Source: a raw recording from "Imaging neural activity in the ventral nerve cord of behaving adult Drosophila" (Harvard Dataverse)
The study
The authors open the dorsal thorax of adult flies, removing flight muscle and part of the gut, to image nerve cord neurons by two-photon microscopy while the legs stay free to move.

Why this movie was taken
It is one of many trials recording MDNs, which earlier work showed drive backward walking when artificially activated; their natural activity was unknown. An adult female is tethered on an air-supported ball. Left: x-z cross-section of the neck connective, 0.145 µm/px horizontally, depth vertical (scale unknown). GCaMP6s (cyan) reports calcium; tdTomato (red) is activity-independent; both together look white. Spots are not individually identified, and the fly's left/right is unrecorded. Right: infrared side view; yellow is a computed tint for pixels that moved. Frames are means of 2 scans, 0.821 s apart, 0-245.4 s; video starts at 0.8 s. No air puff was detected. Tissue motion is uncorrected; steps and walking direction are not resolved. The paper excluded two MDN experiments for low signal; whether this is one is unknown.

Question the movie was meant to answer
Does calcium in these axons change during spontaneous behaviour, and if so, alongside which movements?

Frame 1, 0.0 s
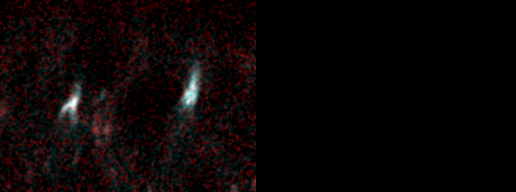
Moonwalker descending neurons carry commands from the brain to the leg circuits of the nerve cord, and here their axons are cut in cross-section as they pass through the neck. Other work describes four of these cells, two per side (PMC13001486), with cell bodies in the brain and axons that cross the midline before descending. Forcing them to fire makes a fly walk backward by recruiting leg premotor neurons (PMC7710706). This trial asks the reverse: when the fly moves on its own, do these axons become active, and with which movements? Spikes admit calcium, which brightens GCaMP6s and fades over a second or more, so brief bursts will blur together. tdTomato ignores calcium, so a shift that dims or brightens both markers points to tissue motion.

Two labelled profiles about 17 µm apart stand out, probably one axon group on each side of the connective. One is forked, perhaps two adjacent axons; their stretch in depth is largely optical. Both contain GCaMP6s and tdTomato, with relatively more GCaMP6s in the unforked profile. That could mean higher calcium or simply different expression, so a single frame cannot establish activity. Behavioural video has not begun, so the fly's movement state is unknown.

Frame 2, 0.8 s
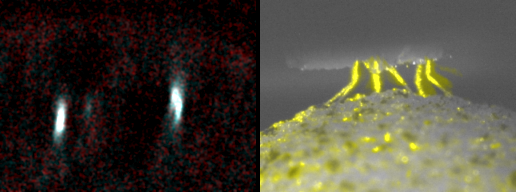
The fly is moving its legs and turning the ball: the legs are marked as moving, and so are many of the ball's surface speckles. This fits walking or pushing, though direction cannot be read. Leg and body forces are probably also pulling on the neck, because both axon groups and the faint profile between them shift the same way by about 2 µm and sink in depth.

Both axon groups look brighter, but GCaMP6s and tdTomato rise together. The axons have therefore probably become better focused or steadier within the scan; a calcium rise should lift GCaMP6s alone. A small one could still be hidden by the near-saturated signal. The unforked group's excess of GCaMP6s is now smaller, but most of both bright cores has reached saturation, so a fixed expression difference between the groups remains possible. The fork has also closed into one streak, so it may have been one axon group blurred between two positions rather than two adjacent axons. Movement is now evident, but MDN activation is not.

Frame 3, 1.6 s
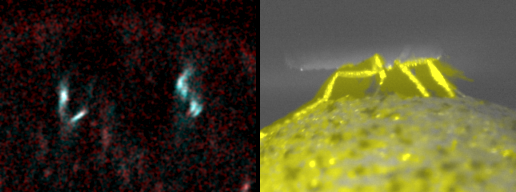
The fly is moving more vigorously, and its neck tissue is being displaced quickly. The legs have gone from nearly upright to widely spread, with broad swept areas between them, and much more of the ball's surface has moved. This could be a strong step, a push or a struggle.

The axon groups now look torn: one is hooked, and the other is split into two offset pieces. Axons cannot rearrange like this in under a second, so the connective probably jerked while the scan was passing through its depth, and averaging two scans added to the distortion.

Both markers have dimmed, as expected from motion, but GCaMP6s now exceeds tdTomato, most clearly in the split group. Calcium may have risen with the movement, yet the excess may simply be visible again because the signal is no longer saturated, and part of it could be a fixed expression difference between the groups. MDN activation remains possible but unproven.

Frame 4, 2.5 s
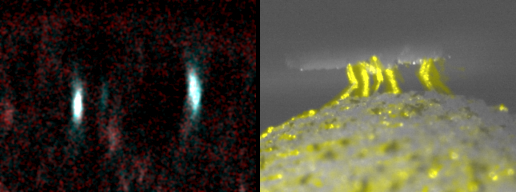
The fly is still moving its legs, but less forcefully, and the strain on its neck has eased. Its legs have come back from the wide spread to a more upright stance beneath the body. They are still marked as moving, but the swept areas between them are smaller and much less of the ball's surface is marked. This fits the end of a vigorous step, push or struggle, with smaller movements continuing.

Both axon groups are compact streaks again, about 17 µm apart, and their upper parts have shifted together by roughly 2 µm. This quick recovery supports a brief jerk as the cause of the hooked and split shapes.

GCaMP6s and tdTomato have brightened together, as expected when axons come back into focus and hold steadier. A slight GCaMP6s excess persists in the previously split group, which could be residual calcium or its usual expression balance. The other group's core is near saturation, so a calcium change there could be hidden. No MDN response can yet be tied to the vigorous movement.

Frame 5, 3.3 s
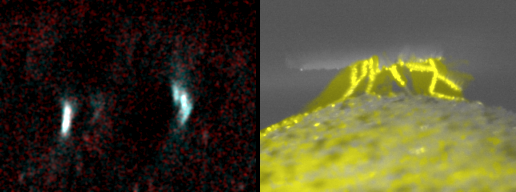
The fly is again pushing or stepping hard, so the quieter moment at 2.5 s was a lull between strong movements and not the end of the activity. The legs are spread wide with broad swept areas between them, and motion is marked over most of the ball. The neck moves with them: both axon groups shift the same way by about 1.5 µm and sink in depth.

The group that split during the first strong movement has split again, into pieces about 1 µm apart, while its partner stays compact. A jerk could do this if it came while the scan crossed depths that mainly held this group. The other possibility is two neighbouring axons, so that idea should stay open.

The split group is dimmer and still shows a mild GCaMP6s excess, no clearer than before; its partner looks balanced but near saturation. Two strong movements have now coincided with displacement, but neither with a convincing calcium rise in MDNs.

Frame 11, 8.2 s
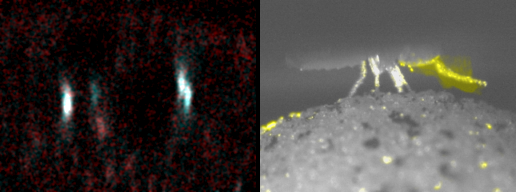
The fly has gone from vigorous whole-body movement to supporting itself while moving one outer leg. Strong leg movement and ball rotation continued to about 5.7 s, then weakened. Now the ball is almost still and the supporting legs barely move, while the outer leg is extended off the ball and sweeps through the air. It could be reaching, kicking or searching; its purpose is unclear.

As the load eased, both axon groups rose together in depth, reversing the earlier sinking. At 5.7 s the usually compact group also broke into two pieces while its partner bowed, so splitting is not peculiar to one group, which favours jerks. The other group still has a slight stagger with the ball nearly still, so neighbouring axons remain possible there.

The GCaMP6s balance has not clearly changed: the staggered group keeps its mild excess and its partner stays near saturation. MDN calcium therefore shows no obvious fall on stopping, but under a second of near-stillness is too short for GCaMP6s to decay fully.

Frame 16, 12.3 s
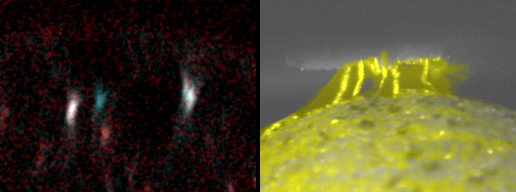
The MDN axons probably lost calcium while the fly rested, the first change here that displacement does not easily explain. The fly put its outer leg back on the ball by 9.0 s and stood almost motionless through 10.7 s. Over those seconds both axon groups shifted from GCaMP6s-rich or balanced toward relatively more tdTomato, even at their unsaturated edges. That pace suits GCaMP6s decay after earlier activity, so the mild excess during movement was not only fixed expression. The GCaMP6s-rich profile between them did not fade, which argues against a general loss of green detection, although changing focus could still contribute.

Vigorous leg movement and ball rotation resumed by 11.5 s. One group split while the middle profile bent alongside it, strengthening the jerk explanation. By 12.3 s GCaMP6s has partly recovered in the other group's core, but its partner still leans toward tdTomato. Renewed MDN activity with movement is plausible, but one bout cannot establish it, and walking direction remains unknown.

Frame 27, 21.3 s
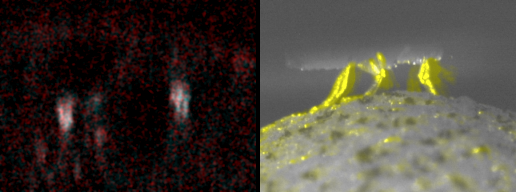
MDN calcium probably rose and fell on both sides together, but not in step with how hard the fly moved. During vigorous leg movement and ball rotation at 14.0-15.6 s, both axon groups leaned strongly toward tdTomato. GCaMP6s recovered at 16.4 s, as the ball slowed, and was high in both groups at 18.1 s when strong movement resumed. By 19.7 s it had fallen again, although the legs and ball were still moving hard. This weakens my suggestion that calcium simply falls at rest and returns with movement: MDNs may follow a particular action or walking direction, which cannot be read here.

The GCaMP6s-rich middle profile did not follow these swings, and one group was GCaMP6s-leaning even when dim at 16.4 s, so brightness alone does not explain them; focus still could contribute. All three profiles doubled at 14.0 s, strengthening the jerk explanation. Now the ball is nearly still, some legs keep moving, and both groups lean only mildly toward tdTomato.

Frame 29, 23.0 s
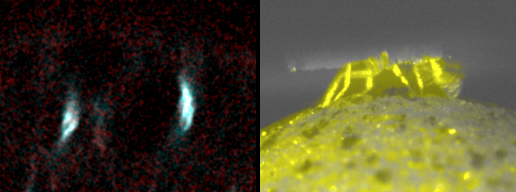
MDN calcium probably rises sharply on both sides as the fly moves from a near-still ball into vigorous leg movement, the clearest coupling so far. Both axon groups leaned mildly toward tdTomato at 21.3 s. GCaMP6s dominates parts of each by 22.2 s as the ball starts to turn, and both whole groups by 23.0 s, when the legs sweep broadly and most of the ball is marked as moving. This pace suits GCaMP6s responding to a burst of spikes. The groups bend, so the neck is moving, but displacement alone should not favour GCaMP6s so strongly in both, and the middle profile does not share the gain.

At 22.2 s each group was split into a GCaMP6s-rich piece and a more tdTomato-leaning piece on the same side. The two averaged scans may have caught the same axons before and during the rise; neighbouring axons with different calcium remain possible.

Because similarly strong movement at 14.0-15.6 s lacked this signal, MDNs probably follow something more specific than effort; whether that is backward walking cannot be read.

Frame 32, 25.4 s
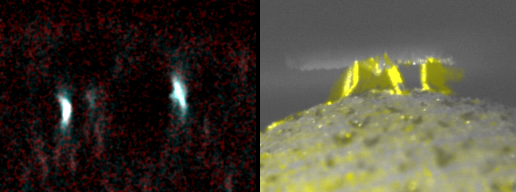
MDN calcium probably stays raised on both sides for more than two seconds after its sharp rise, even as the fly's movement weakens. The legs drive the ball hard through 23.8 s and keep it turning at 24.6 s; now they still move but the ball turns little. Both axon groups stay GCaMP6s-rich throughout, with at most a slight dip in one of them, so no clear decline has begun. Either the neurons keep spiking, or the slow clearance of calcium and GCaMP6s is holding the signal up. Saturated cores could also hide a small fall. Either way, the signal does not drop in step with the legs, which argues that it is not simply a copy of the force or speed of movement.

Both groups forked together at 23.8 s, as a shared jerk would produce. The more GCaMP6s-rich branch lay on opposite sides in the two groups, so my idea that such pieces show calcium before and during a rise does not explain this split simply. As the load eased, both groups rose in depth again.

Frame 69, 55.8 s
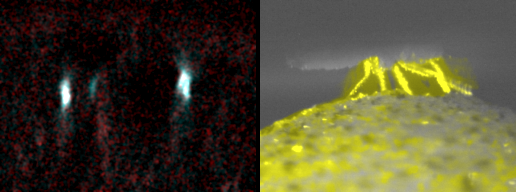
MDN calcium probably goes through two strong bilateral rises, separated by the lowest level so far during sustained vigorous movement. From about 26 to 30 s the fly stands with its ball almost still, and both axon groups drift to near balance, as expected if the earlier GCaMP6s signal decayed. When the legs burst into movement at 31.2-32.0 s both become GCaMP6s-rich, then lose it over the next two to three seconds, starting while the ball is nearly still again. The fall deepens as hard stepping or pushing resumes, and both groups lean strongly toward tdTomato at 35-40 s. They recover briefly to near balance at 41.9 s, lean toward tdTomato until about 51 s, and turn GCaMP6s-rich from 52.5 s. The signal lasts through a pause at 54.2 s and is high now, amid broad leg sweeps.

The legs sweep hard at both the low and the high points, so MDNs probably follow a particular action rather than effort, with backward walking a candidate that cannot be tested here. Calcium below the resting level could mean MDNs are suppressed during other movements, although saturation at rest may hide the true difference. The middle profile keeps its GCaMP6s lean in the trough, arguing against a general loss of green detection.

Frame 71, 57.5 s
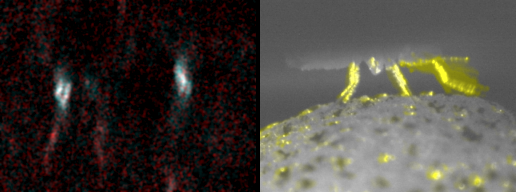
MDN calcium probably stays high on both sides for another second, then starts to fall as the fly stops driving the ball. At 56.6 s the legs still sweep widely and both axon groups remain GCaMP6s-rich, one of them along most of its length. Now the ball is nearly still, the supporting legs move little and an outer leg sweeps through the air, as at 8.2 s. Both groups have dimmed, with patchy, near-balanced cores but GCaMP6s-leaning edges.

GCaMP6s clearance after spiking drops would fit, and this resembles the easing at 25.4 s. However, the middle profile has also faded and a tdTomato-rich streak has appeared beneath one group, so a changed focal position probably contributes.

That group opened into a loop at 56.6 s while the middle profile stayed single, and a narrow gap persists with the ball nearly still. This slightly favours neighbouring axons over jerk alone, though the averaged scans could still produce it.

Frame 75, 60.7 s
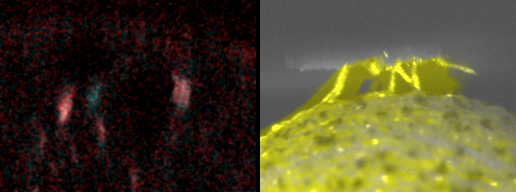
MDN calcium probably falls on both sides as the fly rests, and keeps falling when vigorous movement resumes. Through 59.1 s the ball and supporting legs are still, and both axon groups pass from near balance to a tdTomato lean over about 1.6 s, a pace that suits GCaMP6s decay. The middle profile keeps a visible GCaMP6s signal meanwhile, arguing against general green loss, although both groups sink in depth and focus could contribute. One outer leg keeps sweeping during this fall, so that movement alone probably does not engage MDNs.

At 59.9 s the legs burst into broad sweeps and the ball turns, as at 22-23 s, but both groups lean further toward tdTomato by now. Starting to move from rest is therefore not sufficient for the MDN signal.

Both groups doubled at 59.9 s by a similar 3-3.5 µm and have since rejoined, as two displaced scans averaged together would produce. The gap I took to favour neighbouring axons at 57.5 s had closed by 58.3 s, weakening that reading for that group. Its partner, however, shows two strands about 1 µm apart at 58.3 s, with the supporting legs still, which a jerk explains less easily.

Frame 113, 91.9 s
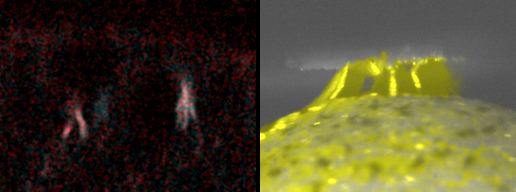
MDN calcium probably surges on both sides at 67-70 s, then falls low and makes smaller recoveries, all while the fly keeps moving its legs and turning the ball. Both axon groups lean clearly toward tdTomato until about 64 s. The ball slows at 66.5-68.1 s, and by 67.3-69.8 s both groups are GCaMP6s-rich, a signal only somewhat weaker than those near 23 and 55 s. It has faded by 71.4 s as the ball turns fast again, and both groups reach a strong tdTomato lean by about 80 s. Smaller partial recoveries follow, near 85 s, just after another brief slowing of the ball, and near 91 s.

The rises at 67 and 84 s both come as the fly slows and then drives on, as happened at 21-23 s. That could mark a change of action, such as a stop or reversal, although walking direction is unread, and a slowing at about 77 s brought no rise. The middle profile is too faint through much of this stretch to serve as a control, but both groups' gains lie in GCaMP6s relative to tdTomato, which displacement alone should not produce.

Both groups split at 76.3 s and fork now, as a shared jerk would produce.

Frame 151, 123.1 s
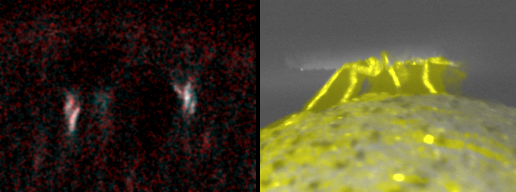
MDN calcium probably makes several brief, partial recoveries over this half minute, roughly 7-10 s apart, without reaching the strong bilateral signals seen near 23, 55 and 69 s. The fly moves its legs and turns the ball throughout. Both axon groups rise from a clear tdTomato lean toward balance near 98.5, 105-107, 113 and 122-123 s, closest to balance at 113 s, and sink back between them, for example near 102, 110 and 120 s. Repeated bursts of MDN spiking, each smoothed by slow GCaMP6s decay, would look like this.

The two groups rise and fall together. One keeps more GCaMP6s relative to tdTomato, but it has done so by a similar margin since the start, so this difference looks like expression or focus and gives no evidence of side-specific activity. In other work the four MDNs are coupled by gap junctions and fire synchronously (PMC13001486, a preprint), which fits shared swings.

The rise near 105 s comes as the ball briefly slows, but others come during fast ball rotation, so ball speed alone does not set MDN calcium. Both groups fork together at 112.4 s, again suiting a shared jerk.

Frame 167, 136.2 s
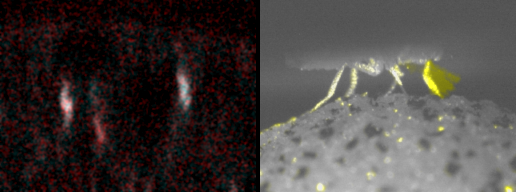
MDN calcium probably surges on both sides around 129.7 s, giving another strong bilateral signal like those near 23 and 55 s. At 125.6-127.2 s the fly moves vigorously while both axon groups lean clearly toward tdTomato. The rise starts at 128.0 s, as the ball briefly slows, and both groups are GCaMP6s-rich by 128.8-129.7 s as it turns fast again. They return to near balance by 132.1-133.8 s with the legs and ball still moving, and to a clear tdTomato lean by 135.4 s. The ball's speckles streak at both 129.7 and 133.8 s, yet calcium is high only at the first, so ball speed again fails to explain it. A specific action, perhaps a stop or reversal, remains the better guess.

At 129.7 s each group appears twice, about 2 µm apart, and all four pieces are GCaMP6s-rich. If they are displaced views of the same axons, calcium was high in both averaged scans. The faint middle profile shows no matching gain.

Now the fly supports itself almost still while one outer leg sweeps, and both groups have regained some GCaMP6s since 135.4 s. Calcium is therefore probably rising as the fly stops, which leftover signal cannot explain, though focus could contribute.

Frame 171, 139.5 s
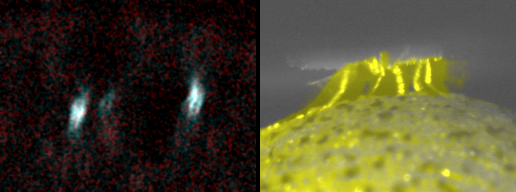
MDN calcium probably climbs on both sides while the fly is still standing, before it launches into vigorous movement, the clearest sign yet that it may precede an action. From 136.2 to 137.9 s the ball is almost still. Over that time both axon groups go from a slight tdTomato lean through near balance at 137.1 s, when the fly is almost motionless, to GCaMP6s-rich at 137.9 s, with only slight leg movements marked. By 138.7 s the legs sweep broadly and the ball turns, and GCaMP6s stays high now. The axons barely shifted during the rise, and the tdTomato-rich streak beside the middle profile kept its balance, so motion or lost red detection is unlikely. A climb of nearly two seconds during stillness fits a descending command or preparation better than feedback from vigorous stepping. However, direction is unread, earlier rests saw calcium fall, and the 59.9 s start lacked the signal.

At 138.7 s a jerk doubles both groups, and in one, each copy contains two strands about 1 µm apart. Two averaged scans do not easily turn one axon into four strands, so neighbouring axons now look likely there, as expected if the two MDNs of one side run together.

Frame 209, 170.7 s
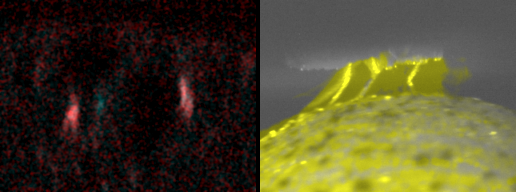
MDN calcium probably declines on both sides over about eight seconds after the 139.5 s signal and then stays mostly low, although the fly keeps moving. The groups pass through near balance by 141-143 s and lean clearly toward tdTomato by 144.4 s, while the legs still sweep broadly and the ball turns. The shift in balance suits spiking that stopped or weakened, smoothed by slow GCaMP6s decay. If the earlier rise did precede this bout, the command apparently did not last through it.

Two partial recoveries interrupt the low, at about 149 s and 164-166 s, both in the two groups together. The ball had briefly slowed shortly before the first, but not before the second. The lean is deep at 157-160 s and again now, during sustained hard stepping or pushing. An outer leg is held off the ball at 165.8 s, but also at 155.1 s without such a rise, so that posture alone does not explain it. The middle profile keeps its GCaMP6s lean from 155.1 s, arguing against general green loss.

Both groups fork by about 1-1.5 µm at 165.8 s, which fits a shared jerk and does not test whether one contains neighbouring axons.

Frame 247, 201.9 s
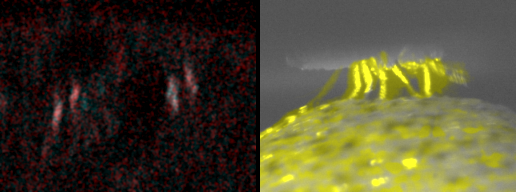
MDN calcium probably stays very low for about 15 s of walking or pushing, then rises twice on both sides. The legs sweep broadly and the ball turns in nearly every moment, yet both axon groups lean strongly toward tdTomato until about 187 s. Both make a small gain at 188.8 s and slip back by 193 s. At 194.6-196.2 s both rise to near balance with GCaMP6s-leaning stretches, a smaller signal than those near 23 and 55 s, and it fades over the next five seconds. The two groups move together, with the usual margin between them, so nothing here points to activity on one side only. The middle profile keeps its own GCaMP6s lean throughout, including the deep low, arguing against a general green change.

The larger rise comes without the ball slowing, so a lull in movement is not necessary for MDN activity.

Now both groups have doubled by about 2.5 µm in the same direction, as a shared jerk would produce. In each, the same-side copy retains more GCaMP6s, perhaps because the two averaged scans caught calcium changing. The legs are gathered more upright, and the ball slows just after this, at 202.7 s. One group opened into a loop at 181.4 s beside a single partner, modestly supporting neighbouring axons there.

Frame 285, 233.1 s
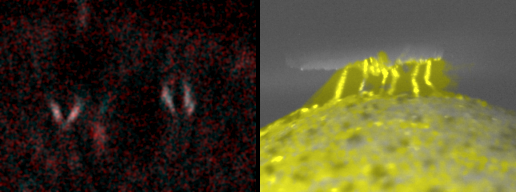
MDN calcium is probably low through most of this half minute of stepping or pushing, with two clear recoveries on both sides. The legs sweep broadly and the ball turns, yet both axon groups lean clearly toward tdTomato through most of 205-218 s. They recover partly at 221-222 s, fall back to a clear lean by about 226 s, then climb more strongly to near balance, with GCaMP6s-leaning stretches, at 230.6 s. That second signal is already easing now. Both are smaller than the strong signals near 23 and 55 s. The groups rise and fall together, which fits MDNs on both sides firing as a unit.

The middle profile is GCaMP6s-leaning both in the low at 228.2 s and at 230.6 s, so a general green change is unlikely to explain the difference. A tdTomato-rich streak below it, seen now and at 217.5 s, indicates changing focus, which could still contribute.

Both groups are doubled by about 2.5-4 µm at 222.4 s and now. Doubled groups that leaned strongly toward tdTomato at 14.0 and 59.9 s show that jerking alone does not produce the signal.

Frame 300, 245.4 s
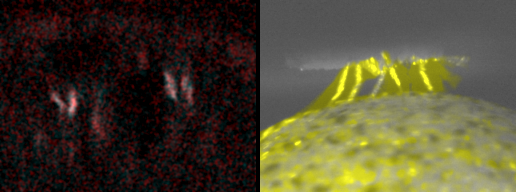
MDN calcium probably surges once more on both sides at 234.7-236.4 s and falls again within about five seconds while the fly keeps moving. The ball slows at 233.9 s, and both axon groups then become GCaMP6s-rich, one strongly, as the legs drive on. By 237.2 s the signal is easing, and by 238-241 s both lean clearly toward tdTomato, although the legs sweep and the ball turns. The middle profile changes little between the peak and the low, so a general green change is unlikely. A second, smaller recovery reaches near balance at about 242 s, again just after the ball slows, and both groups lean toward tdTomato now.

The groups are compact at the peak and doubled during both the early fall and the low at 239.7 s, weakening any link between MDN activity and neck-jerking movements.

Across the trial, MDN calcium probably does change during spontaneous behaviour, almost always on both sides together. It tends to be lower during sustained vigorous movement and to rise across brief slowings of the ball, though many rises come without one and some slowings without a rise. Backward walking remains a plausible but untested match.

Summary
Moonwalker descending neurons carry commands from the brain through the neck to leg circuits; in earlier work, forcing them to fire made flies walk backward. Here two axon groups, about 17 µm apart and probably one per side, shift and often double as moving legs jerk the neck, so GCaMP6s must be judged against tdTomato. That balance swings several-fold and almost identically in the two groups (correlation 0.96), while tdTomato brightness follows it only weakly. MDN calcium was probably high at the start and rose strongly around 22-26, 31-32, 53-57, 67-70, 129-131, 137-140 and 235 s, with smaller rises between, and eased over seconds each time. It was lowest during long stretches of vigorous movement, especially 35-40 s and most of 147-193 s. It probably fell during rest at about 9-11 and 58-59 s, but climbed while the fly stood at 136-138 s. Brief, shared activity in MDNs on both sides would explain this, with slow GCaMP6s decay smoothing each fall. At the end the legs still drive the ball, and both doubled axon groups lean toward tdTomato.

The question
Yes for calcium, only partly for movement. MDN calcium very probably changes during spontaneous behaviour. It is not a readout of effort: on average it is lower during vigorous ball rotation than when the ball is still, and strong movement at 14-16, 35-40 and 59.9 s lacked a rise. One outer leg sweeping off the ball (8.2, 57.5 s) does not explain it either. Across brief slowings of the ball GCaMP6s tends to rise relative to tdTomato, by about 20% on average, and the tendency recurs in another trial of this fly, though it was absent in a different fly. Many rises have no such slowing, and some slowings no rise. A stop or a change of direction, including backward walking, is a reasonable candidate, but walking direction is unread, so that link remains untested. Saturated cores and uncorrected motion limit the measured size of these changes.

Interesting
1. MDN calcium climbed from 136.2 to 137.9 s with the ball almost still, before broad leg sweeps at 138.7 s. Several other rises (21-23, 67, 128, 234 s) also began as the ball slowed. This could be a command to stop or reverse, or preparation for it. Confidence is moderate for the timing at these events and low for the meaning. Reading ball direction at full video speed, plus silencing MDNs, would test it.

2. Both groups had less GCaMP6s relative to tdTomato during sustained vigorous movement than at rest, here and in trials of this fly and of another. Other actions might inhibit MDNs, or MDNs might be partly active while the fly stands. Confidence is moderate that the difference is real, low on its cause, because calcium also fell within some rests. Electrical recordings during forward and backward walking would test it.

3. The two groups rose and fall together, with a steady offset that looks like expression or focus. Other work reports that gap junctions between the four MDN cell bodies synchronise them and that this is needed to start backward walking (PMC13001486, a preprint). Confidence in the shared swings is high; disrupting that coupling while imaging both axon groups would test the cause. The middle profile followed few of these swings and may be a different neuron labelled by the driver; tracing it would identify it.

